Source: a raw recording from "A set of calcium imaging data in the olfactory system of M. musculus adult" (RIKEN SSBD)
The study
In vivo two-photon GCaMP imaging of the adult mouse olfactory system (sensory neuron cell bodies, their axon terminals in olfactory bulb glomeruli, and mitral/tufted cells), comparing activity during nasal airflow and during odors at several dilutions.

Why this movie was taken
It is one of a series of repeated trials at different airflow rates (50, 100, 200 and 300 are listed for this field); this is field anterior3, rate 200 (probably mL/min), trial 4. It shows olfactory sensory neuron axon terminals in glomeruli; GCaMP (variant not recorded) brightens when calcium rises. Both panels show the same 509 x 509 µm field, 1.99 µm per pixel. Left: fluorescence in gray, fixed contrast, lightly smoothed. Right: dF/F against the mean of 0-9 s, 4 µm blur: black no change, red +12%, yellow +32%, white +60% or more, blue -10%, cyan -20%. There are 104 frames, 0.429 s apart, 3-frame running mean, covering 0.0-44.2 s of a 45 s recording. Stimulus times are not recorded; onset at about 13 s is only inferred from other sampled trials, and the end is unknown. No motion or bleaching correction; detector offset not subtracted. Single sniffs cannot be resolved, and fast flicker or banding may be aliasing. The recording was not chosen for its content and may be uneventful.

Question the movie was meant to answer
Does calcium in the sensory axon terminals change during nasal airflow at this rate, and if so, where and when?

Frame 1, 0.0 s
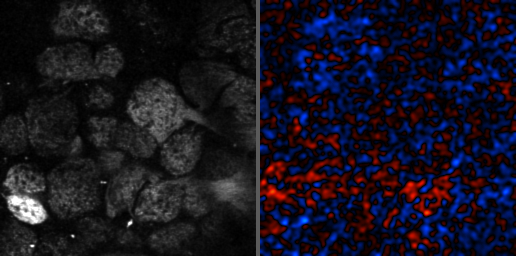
Olfactory sensory neurons send their axons to the surface of the olfactory bulb, where they end in glomeruli, the rounded, tightly packed territories seen here. In mice generally, each glomerulus gathers axons from neurons expressing the same odorant receptor, and their terminals release glutamate onto mitral, tufted and periglomerular cells. Spikes open presynaptic calcium channels, so GCaMP in these terminals reports input to the bulb before the local circuit has transformed it. Tapered, streaky bundles joining some glomeruli are probably incoming axon fascicles. The dark gaps probably hold unlabelled periglomerular cells, glia and vessels.

The experiment asks whether airflow itself drives this input. Many sensory neurons are known to respond to mechanical force as well as odor, and moving air may also carry trace odorants.

For now the terminals appear to be near rest. Resting GCaMP signal differs greatly between glomeruli, one small one being far brighter than its neighbours, but this may reflect expression as much as calcium. Relative to the 0-9 s mean, most of the field is fine-grained noise. A cluster of glomeruli near one axon bundle, and others beside the brightest glomerulus, sit modestly higher, perhaps from ongoing breathing-linked or spontaneous input, though slight tissue movement could do the same.

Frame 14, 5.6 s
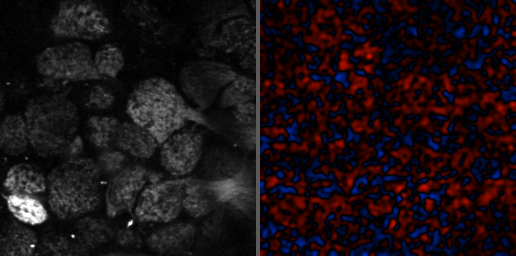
The sensory terminals stay near rest, with no glomerulus building up a sustained calcium signal before the inferred airflow onset. The early elevations beside the axon bundle and the brightest glomerulus largely fade within about 2 s, and a weaker, patchy rise returns in the lower glomeruli near 3.9 s. This weakens any reading of them as steady input. They could be brief bouts of breathing-linked or spontaneous firing, but they are barely larger than the frame-to-frame flicker.

By 5.6 s most of the field sits a few percent higher. Terminals driven through particular receptors should change glomerulus by glomerulus, yet this shift runs across glomeruli, axon bundles and the dark gaps alike, partly in horizontal bands, so breathing-related tissue movement or aliasing is the likelier cause. The small glomerulus of the upper pair is slightly higher, but too briefly to call a response.

Resting brightness keeps its ranking across glomeruli, consistent with stable differences in expression or resting calcium.

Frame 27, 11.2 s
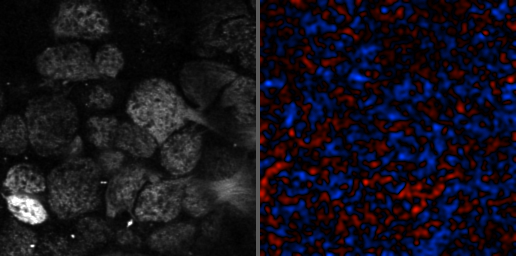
The sensory terminals remain near rest up to 11.2 s, and no glomerulus holds a calcium rise. The small field-wide elevation at 5.6 s drains away over the next second or two, and by 7.3-8.6 s most of the tissue sits a few percent below its own mean before returning to a patchy mix. Glomeruli, axon bundles and dark gaps again shift together, which supports tissue movement or aliased breathing over receptor-specific input. The partial recovery also argues against bleaching as the main cause.

The small glomerulus of the upper pair is now slightly low, so its earlier rise was not a response. Terminals beside the lower axon bundle and along the edge of the glomerulus adjoining the brightest one are faintly raised at 11.2 s. Weak breathing-linked firing is possible there, but the rise is patchy and flicker-sized, and an edge is where slight movement would show.

This gives a quiet pre-airflow reference: a real response should exceed these swings and follow glomerular borders.

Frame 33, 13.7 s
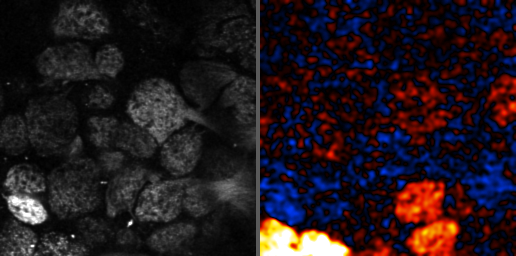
Sensory axons serving a subset of glomeruli have begun firing, and calcium is now entering their terminals. Two dim glomeruli just beyond the brightest one, cut by the field edge, rise first at 13.3 s and mostly pass 60% by 13.7 s, brightening visibly in raw fluorescence too. The glomerulus beside the lower axon bundle and the one below it follow, averaging roughly 13-18%; the large glomerulus with the tapered bundle and one at the opposite field edge rise only by about 3-5%.

Unlike the earlier swings, the stronger rises fill whole glomeruli and stop at their borders, while the brightest pair and the lower bundle stay flat or slightly low. That argues against movement and for input sorted by receptor type. Resting brightness evidently does not predict responsiveness.

The timing fits the inferred airflow onset, so force or trace odorants in the air could be the drive. Nearly the same onset time and order recur in other trials of this field, which ties the rise to the stimulus. The one-frame lag may still reflect weaker signals emerging later from noise, and frame averaging blurs true onset.

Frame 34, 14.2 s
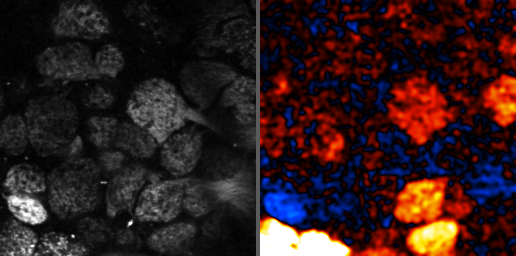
Sensory input is strengthening in glomeruli that had already begun to respond, and the two weakest candidates now qualify as responders. The large glomerulus with the tapered bundle reaches roughly 10% across its whole outline, and the one at the opposite field edge reaches 13-20%. The glomerulus beside the lower bundle climbs to about 22% and the one below it to about 37%. The strongest pair is beyond 60%, the limit of the dF/F scale, but its raw fluorescence rise has grown by more than half since 13.7 s, so calcium is still climbing there.

More spikes per axon, or more axons firing, probably add calcium faster than the terminals clear it. The graded sizes could reflect receptor sensitivity to the stimulus. The axon bundles hardly change, as expected if calcium enters mainly at terminals.

The brightest glomerulus is now about 10% low. Presynaptic inhibition by periglomerular cells could lower calcium there, but a slight focus shift or drift would look the same. Frame averaging makes this build-up look slower than it is.

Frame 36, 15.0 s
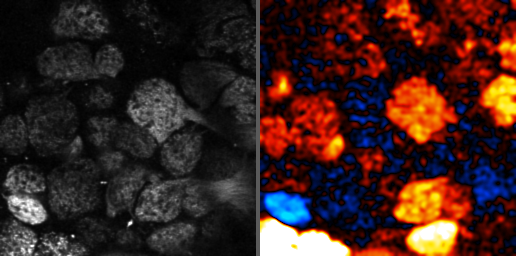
Sensory input is spreading to more glomeruli while most early responders keep climbing. The large dim glomerulus and its neighbour at the field edge rise across their outlines to about 9-11%. A small wedge-shaped structure beside the large one, probably a small glomerulus, reaches about 28%. Three fainter territories join: a very dim small glomerulus beyond the large dim one (about 26%), one next to the opposite-edge responder (about 20%), and a patchy region at the far edge (about 17%). The glomerulus with the tapered bundle reaches about 18%, and the one below the lower-bundle glomerulus about 50%. The strongest pair levels off near its peak in raw fluorescence. The lower-bundle glomerulus peaks at about 28% at 14.6 s and is already easing, so calcium clearance there is beginning to exceed entry.

Later recruitment could mean weaker receptor drive, or simply slower emergence from noise. The axon bundles still show no comparable rise.

The brightest glomerulus falls further, to about 17% low, within its own border, while its partner does not. That makes uniform drift less likely and favours a genuine calcium drop. GABA-B inhibition of these axons is thought to act largely within a glomerulus (PMC7335155), so loss of ongoing firing in its own axons may fit better than inhibition spreading from excited neighbours.

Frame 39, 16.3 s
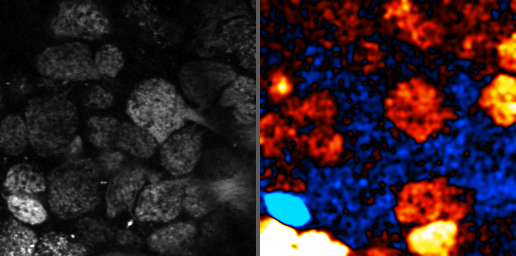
Sensory input is now diverging: some glomeruli hold their calcium, others are already losing it, and one late recruit is still gaining. The lower-bundle glomerulus falls to about 12%. The tapered-bundle glomerulus and the small wedge also decline, to about 11% and 16%. The opposite field-edge glomerulus stays at about 27-30%, and the one below the lower-bundle glomerulus eases only slightly, to about 45%. The very dim small glomerulus climbs to about 35%. The strongest pair remains beyond the dF/F limit, but in raw fluorescence it has lost roughly 15-20% of its peak rise, so even strongly driven input is adapting.

Non-responding glomeruli, axon bundles and dark gaps also slip to roughly 4% low as a small sideways displacement begins, so movement or focus probably exaggerates the smaller losses. The lower-bundle drop is too large for that alone, so spike output there has probably weakened, through receptor adaptation or presynaptic inhibition, and calcium clearance now exceeds entry.

The brightest glomerulus passes the lower dF/F limit; raw fluorescence puts it more than a quarter below baseline, still confined by its border while its partner stays near rest. This strengthens the case for local suppression or lost ongoing firing.

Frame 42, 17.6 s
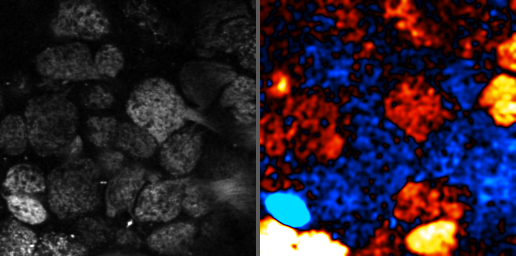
Sensory input has settled into a slow plateau: the early fast losses have nearly stopped, and no new glomerulus joins. The strongest pair stays beyond the dF/F limit, and its raw rise steadies at roughly 70-80% of its peak. The opposite field-edge glomerulus holds at about 30% or more, and the one below the lower-bundle glomerulus eases only slightly. Calcium held this long probably needs continuing spikes, though GCaMP decay and frame averaging would also slow any fall.

Weaker responders, including the tapered-bundle glomerulus, hover near 10%. The lower-bundle glomerulus grows patchier, with small active spots persisting among spaces near baseline. Its axons may be adapting unequally, or terminals may be interleaved with unlabelled dendrites that become apparent as the signal weakens.

The lower axon bundle sinks to nearly 10% low, while nearby non-responding glomeruli are about 4-5% low. These drops are weak or absent in other trials of this field, so a focus shift or movement remains the likelier cause, and the weak responses may be underestimated. The brightest glomerulus deepens to about a third below baseline in raw fluorescence, so its suppression or lost firing is sustained, not transient.

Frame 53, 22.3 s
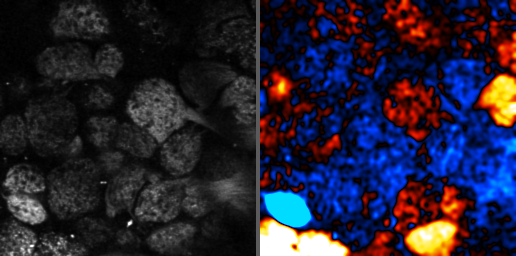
Sensory input is narrowing to the most strongly driven glomeruli, as the weaker ones slowly lose calcium. The glomerulus below the lower-bundle one stays near 42%, and the opposite field-edge glomerulus climbs from about 29% to 33%. The strongest pair stays beyond the dF/F limit, yet its raw rise has sagged to about 70% of peak in one member and 60% in the other, so it adapts too. The large dim glomerulus falls to baseline, mostly by 20.6 s, and its edge neighbour to a few percent, while the adjoining wedge stays patchily active. The tapered-bundle glomerulus thins to about 5%. The lower-bundle glomerulus fades to about 5%, while a small lobe beside it rises to about 14%, perhaps a separate glomerulus.

Non-responding tissue sinks only slightly further, so drift or bleaching exaggerates these losses but probably does not explain them all. Receptor adaptation or presynaptic inhibition could be outweighing weak drive, whereas strongly driven axons probably keep firing. That unevenness argues against a simple stimulus end. The brightest glomerulus has bottomed out at about 40% below baseline in raw fluorescence, with no sign of recovery.

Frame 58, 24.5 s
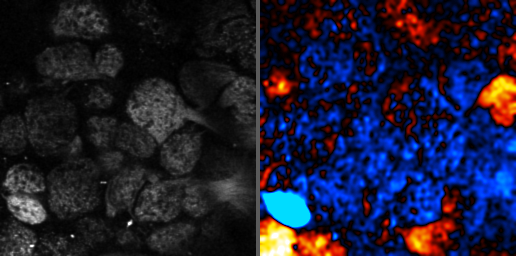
Sensory input is now falling together across the responding glomeruli. In raw fluorescence the strongest pair starts down by 23.6 s, and by 24.5 s it drops back inside the dF/F scale: the longer-lasting member, hereafter the strongest glomerulus, to roughly 50% and its neighbour to about 20%. The glomerulus below the lower-bundle one reaches about 14%, and the opposite field-edge glomerulus about 25% in its upper part and 15% in its lower part. The tapered-bundle glomerulus breaks into near-baseline patches, and the lower-bundle glomerulus ends slightly below baseline.

Non-responding tissue barely changes, so a focus shift cannot explain this. A near-simultaneous loss in strong and weak glomeruli suggests a shared cause, probably the airflow ending after about 10 s, with terminals clearing calcium as spikes stop. The fall comes at nearly the same moment in other trials of this field, including other flow rates, which fits a timed stimulus end better than a chance dip in breathing.

The very dim small glomerulus still holds about 20%, and a dim patchy region at the far edge stays faintly raised. The brightest glomerulus is still nearly 40% below baseline, and has only just begun to lift from its lowest level.

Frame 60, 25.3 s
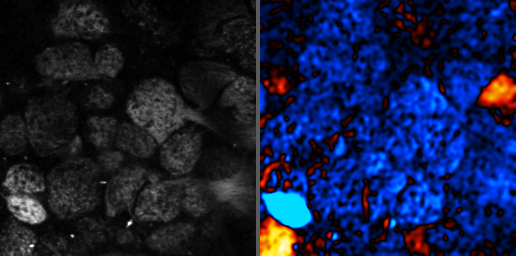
Calcium keeps draining from the sensory terminals, so the fall is lasting rather than a brief dip, which strengthens the case that the airflow has ended. Spikes have probably largely stopped, leaving pumps and exchangers to clear calcium, though GCaMP unbinding and frame averaging slow the apparent decay.

The strongest glomerulus drops to about 35%, while its neighbour falls from about 20% to baseline. The glomerulus below the lower-bundle one retains about 10% only in patches, and the small lobe beside it is gone. The opposite field-edge glomerulus keeps about 20% in its upper part but loses its lower part, perhaps through unequal axon activity or because two glomeruli adjoin there.

The tapered-bundle glomerulus is now several percent low, but non-responding tissue is similarly low, so drift or bleaching could explain this. The brightest glomerulus is recovering: it still lies beyond the lower dF/F limit, but raw fluorescence shows its deficit shrinking from about 40% to a third. Its depression therefore begins to lift as excitation ends elsewhere, as if both followed the same stimulus.

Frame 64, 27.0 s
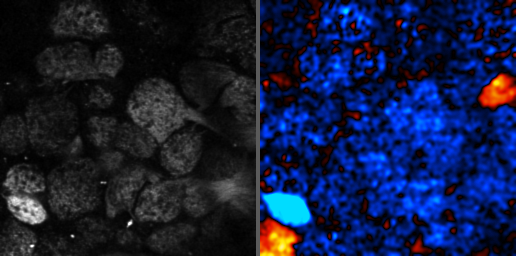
Calcium clearance has slowed, leaving a lingering tail in only a few sensory terminals. The strongest glomerulus eases from about 35% to 25%, and the upper part of the opposite field-edge glomerulus stays just under 20%, far smaller changes than those from 24.0 to 25.3 s. The remaining signal below the lower-bundle glomerulus shrinks to small patches, and the dim far-edge region has faded.

A fast fall followed by a slow tail suggests that most spiking stopped first. The tail could be residual firing, perhaps from trace odorants still bound in the nasal mucus, or slow calcium extrusion and GCaMP unbinding. Its confinement to certain glomeruli hints at receptor-specific drive, but the largest responses would also take longest to reach baseline.

The active upper part of the opposite-edge glomerulus keeps a sharp lower border, favouring two adjoining glomeruli there. The brightest glomerulus continues to recover, to about 25% below baseline in raw fluorescence. Its calcium returns more slowly than most excited terminals lose theirs, whereas the tapered-bundle glomerulus remains only modestly low, much like the surrounding tissue.

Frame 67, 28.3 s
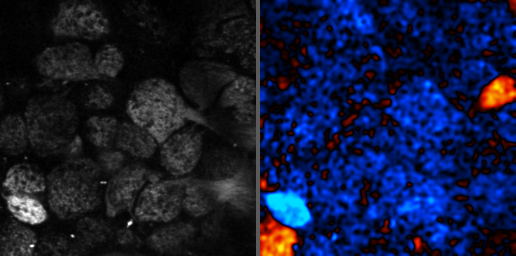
The brightest glomerulus keeps recovering, and about half of its depression has now lifted. Its deficit shrinks from about 25% to 18%, bringing it back inside the dF/F scale, where it looks mottled from about 27.9 s while surrounding tissue changes little. Ongoing firing in its axons may be returning, or presynaptic inhibition may be fading. Recovery began with the main fall in excitation but is slower, so it appears late only because the display limit hid its first seconds.

Excitation persists in two places. The strongest glomerulus eases slightly, to roughly 20%, whereas the upper part of the opposite field-edge glomerulus stays near 20%, perhaps marginally higher. A smaller response that stops falling does not fit simple clearance from a larger peak. It makes residual, receptor-specific firing more likely there, perhaps driven by lingering odorant or ordinary breathing, although 1.3 s is too short to rule out slow calcium extrusion. Elsewhere, the terminals remain near or slightly below their reference level.

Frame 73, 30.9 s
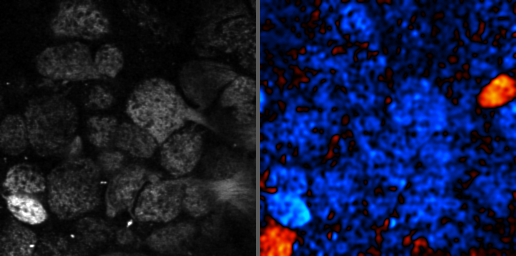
The brightest glomerulus is steadily losing its depression. Its deficit shrinks from about 18% to roughly 12%, with the deepest patches persisting longest near one end. Its partner slips slightly lower instead, so a shared focus shift does not explain the rise. Ongoing firing in its axons may be returning, or presynaptic inhibition may be waning.

Excitation still declines in the strongest glomerulus, which falls from about 20% to 14%, while the opposite-edge one holds near 20% and now exceeds it. Response size therefore does not set how long calcium lingers; receptor-specific residual firing or slower extrusion there could.

The small wedge had returned to baseline by about 25 s and now shows a faint new streak. Slight movement along its border could produce it, and a leftover of the airflow response would not have vanished first.

The tapered-bundle glomerulus and most other tissue stay modestly low, consistent with drift or bleaching.

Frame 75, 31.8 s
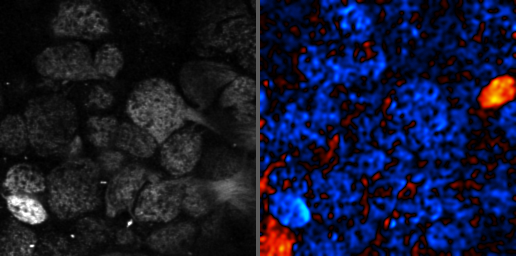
The two residual responses are separating. Terminals of the strongest glomerulus keep losing calcium slowly, to about 12%, while the opposite-edge glomerulus holds near 20%. Its persistence again favours residual receptor-specific firing or slower extrusion there.

The brightest glomerulus continues to recover: most of it is now only about 10% low, with a deeper patch left at the end facing away from the field edge. Its partner and much of the non-responding tissue also move a few percent toward baseline, however, so a shared shift contributes this time.

Thin raised strips line the edge-facing borders of the partner and the tapered-bundle glomerulus, suggesting a slight sideways tissue movement. That could also exaggerate the remaining deficit at the brightest glomerulus's opposite border and the wedge's faint streak, so neither these strips nor the scattered patches qualify as new input.

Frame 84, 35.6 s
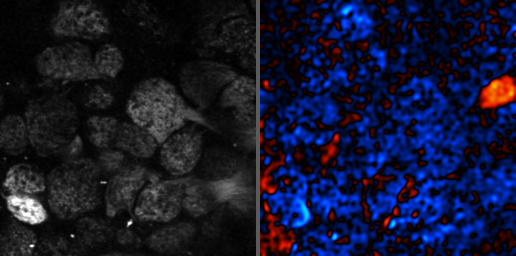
The brightest glomerulus has nearly finished recovering, while the last excitation keeps fading. Its terminals are about 10% low until 33.5 s, then become hard to distinguish from the mildly low surrounding tissue by 35.6 s. Ongoing firing has probably returned, or presynaptic inhibition has waned. The thin crescent still 15-20% low at the border facing away from the field edge is probably displacement: a compact bright speck elsewhere shows paired gain and loss along the same direction. The deep end patch noted at 30.9-31.8 s was therefore probably at least partly movement.

The strongest glomerulus thins to patches near 10%, averaging about 5%. The opposite-edge glomerulus also eases, from about 20% to roughly 17%, so its terminals are clearing calcium slowly rather than holding a fixed level; weak residual firing could still be slowing the fall. The wedge has risen from baseline at 28 s to about 8%, along a border that displacement could sharpen. A similar small late rise appears in most other trials of this field, so weak spontaneous or breathing-linked firing is possible there. No new airflow-sized response appears.

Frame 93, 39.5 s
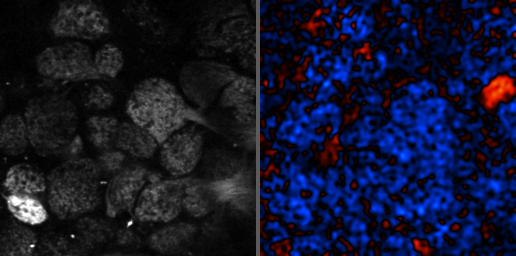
The opposite-edge glomerulus is now the only one with a clear excitatory tail, and that tail is shrinking. Its terminals drop from about 17% to 11-14%, with fluctuations, whereas the strongest glomerulus fades to a small patch by 39.5 s. A decline this slow, some 15 s after the main drop, could reflect weak firing that is waning, perhaps from odorant still bound or from ordinary breathing, or very slow calcium extrusion. Drift alone is unlikely, because the same territory keeps a tail in other trials of this field.

The brightest glomerulus is back among its mildly low surroundings, so its depression has ended. The crescent on its border and the speck's paired gain and loss weaken together at 36.9 s, return by 38.2 s and largely vanish by 39.5 s, confirming that the crescent was displacement.

The wedge stays slightly raised, by about 5-8%, even when that displacement weakens, so movement does not fully explain its signal. The tapered-bundle glomerulus is evenly about 5% low, which bleaching or drift could produce without suppression.

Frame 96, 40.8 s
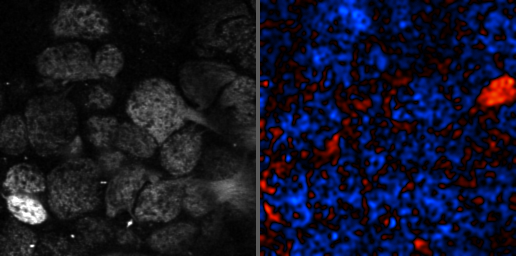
The sensory terminals are largely quiet, apart from the opposite-edge glomerulus, whose calcium is still around 12-13% above its reference level. Nearly all of its visible outline stays filled while the surrounding tissue changes, which suits weak receptor-specific firing or very slow clearance in one set of axons better than a shared drift.

No other glomerulus regains input. The tapered-bundle glomerulus moves a few percent toward baseline along with neighbouring glomeruli and gaps, so its earlier shortfall probably was not suppression. Raised strips return by 40.8 s along the edge-facing borders of the tapered-bundle and brightest glomeruli, and the compact speck again pairs gain with loss, which points to sideways displacement rather than calcium entry.

The wedge keeps a rise of about 8%, but it concentrates into a streak along its border. Movement could sharpen that streak, so weak late firing there remains only plausible. One glomerulus farther from the brightest pair is patchily about 10% low, too partial to call suppression.

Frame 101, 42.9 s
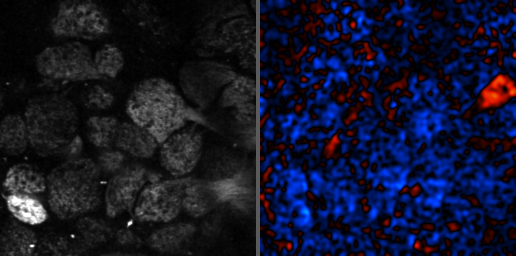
The terminals have nearly all returned to quiet, but the opposite-edge glomerulus still carries a calcium signal of about 12%. That is little more than half its level near 31 s, so the tail is decaying, only far more slowly than calcium left the other responders; a small gap opening inside it from 42.5 s is no larger than the flicker. Waning firing of axons sharing one receptor, or unusually slow calcium extrusion, could both give this course, and the movie cannot separate them.

The wedge stays near 8%. Sideways displacement of the speck peaks around 41.6 s, when its paired gain and loss and the crescent beside the brightest glomerulus are strongest, then largely subsides by 42.9 s. The wedge narrows slightly but does not follow that cycle, which favours a weak calcium signal over movement.

The distant glomerulus that was patchily 10% low returns toward baseline by 42.9 s, so that dip was not lasting suppression. No terminals are newly recruited.

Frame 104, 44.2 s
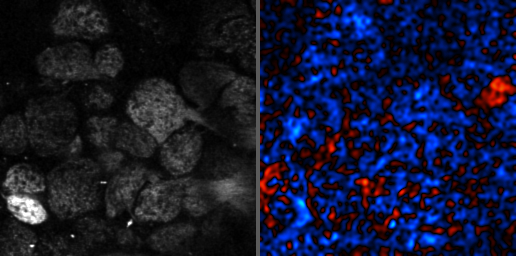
The sensory terminals end the recording almost quiet, and the last clear excitatory tail, in the opposite-edge glomerulus, keeps shrinking and is starting to break up. Its signal thins from its lower side, averaging only about 10% across its core by 44.2 s. This continues its slow decline, as expected if weak firing wanes or calcium is slowly cleared.

Sideways displacement returns from 43.8 s: the edge-facing side of the brightest glomerulus's partner rises, the brightest glomerulus's opposite border falls, and the speck pairs gain with loss. New patches in the glomerulus beside the lower-bundle one lie mostly on its edge-facing side, so they are probably movement rather than new input. The wedge's signal now stretches into a streak beyond its outline, so movement contributes to it as well.

Overall, near the inferred airflow onset, calcium rises in a subset of terminals from 13.3 s, falls mainly after 23.6 s, and drops by about 40% in the brightest glomerulus, recovering once the others fall. This trial cannot separate mechanical drive from trace odorants.

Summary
Olfactory sensory neurons carry nasal input to bulb glomeruli, which in mice generally each gather axons sharing one odorant receptor. Spikes admit calcium into their terminals, and GCaMP reports it.

Until about 13 s the terminals stayed near rest, with only small shifts that crossed glomerular borders. At 13.3 s two dim glomeruli beside the brightest one began rising, mostly passing 60% by 13.7 s. By 15.0 s several others had joined, at about 10% to 50%, and each rise largely filled its glomerulus. Weaker responders declined from about 15 s, probably through adaptation or presynaptic inhibition. The strongest pair also sagged to about 60-70% of its peak in raw fluorescence, while a few glomeruli held or slowly gained. From about 23.6 s calcium fell across the remaining responders within about 2 s, as if the drive had ended.

The brightest glomerulus did the opposite. It fell to about 40% below baseline by 21 s, began recovering at about 24.5 s as the others fell, was half recovered near 28 s and reached its surroundings by about 35 s. One edge glomerulus kept a tail near 20% until about 32 s, which then declined slowly to about 10% at the end.

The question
Largely answered. Calcium in sensory terminals clearly changes: a subset of glomeruli rises from 13.3 s, stays raised for up to about 10 s and falls mainly from 23.6 to 25.3 s, while one glomerulus drops and recovers. The frames at 13.7, 15.0 and 25.3 s show this best, against the quiet period before 13 s. Responses follow glomerular borders and appear in raw fluorescence, so movement cannot explain the main rises.

Two other trials at this rate repeat the pattern and timing. Single trials at 50, 100 and 300 keep the same onset and end, but sustained responses are weaker at the lower rates and mostly larger at 300, so the link to airflow is strong. The stimulus times themselves are still unrecorded, rate dependence rests on one trial per other rate, and nothing here separates mechanical force from trace odorants. In earlier work, about half of glomeruli showed airflow responses in their sensory axons (PMC13116878).

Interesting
1. The brightest glomerulus loses calcium while adjoining ones are strongly excited. The drop recurs in every trial examined, from about 20% at rate 50 to 30-40% at 200 and 300, so a chance focus change is unlikely. Sensory axons fire at rest (PMC13116878), and GABA-B inhibition of them is thought to be largely intraglomerular (PMC7335155), so lost ongoing firing seems likelier than inhibition from neighbours. I am confident of the drop, not of its mechanism. Recording the same axons' cell bodies, or blocking GABA-B receptors at the bulb, would test it.

2. Only the upper part of the opposite-edge responder keeps a tail after the main fall, ending at a sharp border, and it does so in other trials too. This suggests two glomeruli, one with waning receptor-specific firing or slow calcium extrusion. I am fairly confident of the tail, less so of its cause. Longer trials, receptor-tagged axons and briefly blocking nasal flow would help.

3. Some responders fade within seconds while others hold a plateau, and at rate 50 even the stronger ones fade early. Adaptation may differ between receptor types, or inhibition between glomeruli. I am confident that timing differs, less so about the cause. Repeated trials across flow rates, filtered air and simultaneous recordings from sensory cell bodies could separate these.

